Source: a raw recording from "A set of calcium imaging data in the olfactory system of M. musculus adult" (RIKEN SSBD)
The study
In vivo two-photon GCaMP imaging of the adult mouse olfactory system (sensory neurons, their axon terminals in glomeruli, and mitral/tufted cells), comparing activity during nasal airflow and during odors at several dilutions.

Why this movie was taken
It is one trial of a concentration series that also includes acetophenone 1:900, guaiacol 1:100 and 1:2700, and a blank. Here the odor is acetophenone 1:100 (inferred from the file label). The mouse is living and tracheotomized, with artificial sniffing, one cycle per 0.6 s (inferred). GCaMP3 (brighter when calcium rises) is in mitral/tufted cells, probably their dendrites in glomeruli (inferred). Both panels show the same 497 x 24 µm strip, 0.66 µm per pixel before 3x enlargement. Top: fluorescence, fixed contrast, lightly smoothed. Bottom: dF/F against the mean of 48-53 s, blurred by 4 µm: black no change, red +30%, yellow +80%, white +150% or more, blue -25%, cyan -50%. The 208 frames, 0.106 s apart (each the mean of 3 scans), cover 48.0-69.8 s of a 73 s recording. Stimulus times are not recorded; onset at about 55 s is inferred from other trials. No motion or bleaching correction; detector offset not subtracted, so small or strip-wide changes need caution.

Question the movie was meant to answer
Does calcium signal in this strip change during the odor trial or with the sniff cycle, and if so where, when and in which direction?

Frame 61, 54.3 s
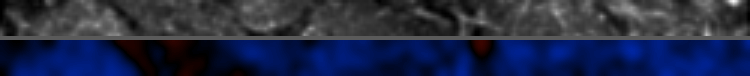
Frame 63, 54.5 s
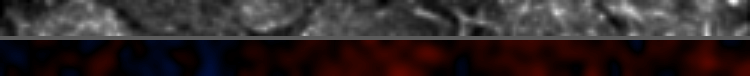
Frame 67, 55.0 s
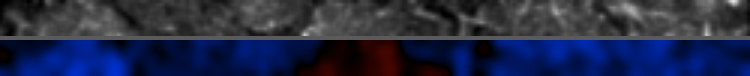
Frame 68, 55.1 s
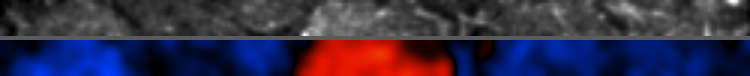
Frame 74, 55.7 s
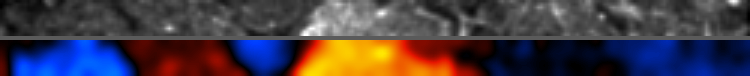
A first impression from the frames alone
Normally leading tufts miss their sniff before or as the middle glomerulus activates. At baseline the tufts beyond the dendrites and the far tufts rise slightly ahead of the others in each sniff. At 55.0 s, when that rise is due, they are still about 10% low, while the middle glomerulus is only about 4% up. Its steep rise comes at 55.1 s. The bright tuft also misses the same sniff. If the loss starts no later than the excitation, inhibition driven by this middle glomerulus is a poor explanation for the first missed beat. Loss of sensory drive, receptor antagonism by acetophenone, a changed air stream, or inhibition from faster glomeruli outside the strip fit better. Odorants are known to antagonise some receptors. The blank trial also lowers the bright tuft, but the far tufts rise there, so the far tufts are the cleaner test.

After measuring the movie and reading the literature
Some glomeruli skip the first odor sniff
When an odor arrives, some patches of mouse smell-circuit dendrites skip or blunt their usual sniff-locked calcium rise on that very sniff, but with acetophenone a neighboring patch is excited at about the same time or earlier, so timing does not clear that neighbor as the cause.

What cannot be decided comes first: inhibition and loss of sensory drive are not separable here. Valve times, sensory-axon signals, drug block and repeats are all missing.

The mitral and tufted dendrites pulse with each artificial sniff, about every 600 ms. I extrapolated that rhythm across odor onset; the threshold used gave 0 false alarms in 500 baseline pseudo-onsets.

The missed beat is real. In acetophenone 1:100 the far, beyond-dendrite, bright and round tufts all stay low when a rise is due; far lies at -25 to -15% although every baseline sniff peaked at +2.8% or more. The far beat is missed or blunted in 4 of 4 odor trials and 0 of 1 blank, weakest in acetophenone 1:900. Movement is 0.1 pixel or less. The blank is not neutral, since several regions fall and far rises from about 55.6 s.

The 'leading' premise is half right: far leads middle by 13-27 ms in 5 of 5 baselines, the beyond tufts do not.

The order claim is not confirmed. Middle looked only 4% up at 55.0 s because a trough was due; its excess is 21-29% in 36 of 36 model variants. All four losses pass threshold one frame later. On normalized timing, far against middle is unresolved in this trial (20 of 36 variants put far first), while bright and round are later in 36 of 36. In acetophenone 1:900 middle is first in 36 of 36. Thus timing does not make middle-driven inhibition unlikely for acetophenone.

Against a middle-only account, far falls before middle in 2 of 2 guaiacol trials. Only 1 of these 2, guaiacol 1:2700, has losses ahead of every excited column, by two frames; guaiacol 1:100 is a tie. Glomeruli outside the 24 µm strip remain possible.

Could processing have made this? Three-scan averaging (106 ms) and smoothing cannot produce region-specific missed beats, but they blur order below one frame, as does interpolation. An uncorrected detector offset scales the percentages without moving onsets. Scattered light from excited neighbors could mask small losses. The thin strip hides other glomeruli.

The nearest opened paper, PMC8059884, shows suppressed tufts usually receive less glutamate; PMC8578712 finds suppression survives GABA-B block and vanishes with ionotropic glutamate blockers. The likely source, Iwata et al. 2017, could not be read. What is left as new is single-beat timing in one animal.

Verdict: repeatable first-sniff suppression of a known kind, cause untested. The argument against the middle glomerulus rests on a baseline misreading.

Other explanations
1. Inhibition driven mainly by the middle glomerulus (about 20% for acetophenone). For: middle first in Acp900; first by threshold in Acp100. Against: far ties with it in Acp100, and far falls without middle in guaiacol.
2. Receptor antagonism / inverse agonism removing airflow-driven input (about 30%, alone or mixed). For: beat absent from its due time; suppression mirrored by reduced glutamate in PMC8059884. Against: far is suppressed by both odors; suppression was abolished by ionotropic glutamate blockers in PMC8578712, as expected of circuit inhibition, although these also remove excitatory drive.
3. Inhibition from early glomeruli outside the 24 µm strip (about 30%, alone or mixed). Compatible with every trial; cannot be tested.
4. Changed air stream at the valve (about 10%). For: the blank is not neutral; from about 55.6 s bright, round and middle fall by about 17-26% and far rises by up to 27%. Against: in the blank the first beat is nearly intact and far rises. One blank only.
5. Imaging or processing artefact of the missed beat (<5%): no shift, sharp region borders, different regions by odor. The fine ORDER, however, is limited by processing: see full report.
Rivals 1-3 overlap, so the figures need not add up to 100%.

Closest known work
Nearest, opened by passages: PMC8059884. Mitral/tufted suppressive calcium responses nearly always accompanied by reduced glutamate signal. Same: tuft-level odor suppression with sniff-linked dynamics. Differs: averaged presentations; no first missed airflow beat timed against a neighbor.
PMC8578712 (opened by passages): suppression persists under GABA-B block, vanishes with ionotropic glutamate blockers. Differs: no onset order.
PMC6597857 (opened by passages): inhalation-linked suppression in mitral/tufted cells under artificial inhalation; says suppression is commoner at 2 Hz. Differs: GCaMP6f, 0.25 Hz, no order test.
PMC7335155 (opened by passages): widespread antagonism in sensory neurons, for mixtures; cites Inagaki et al. 2020 (not opened). Differs: not loss of airflow drive.
PMC13116878 (abstract only): airflow-evoked sensory spiking contributes to basal glomerular activity.
Left as new: only the single-beat timing, in one animal and one trial per condition.

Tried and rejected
Scoring frame 67 against the 48-53 s mean: hides that a trough was due. Second-glomerulus region as timing reference: rejected, sd 5-8% and drifting. Motion: rejected. Fine lags from one fitted model: rejected after 36 variants changed the sign for far in Acp100. The claim that far loss precedes every excitation by 80 ms in Gua100: withdrawn, a column scan gives a tie at frame 68. Positive controls: the method finds the opposite-sign far rise in the blank and the early far loss in Gua2700; 0 of 500 false alarms in baseline.

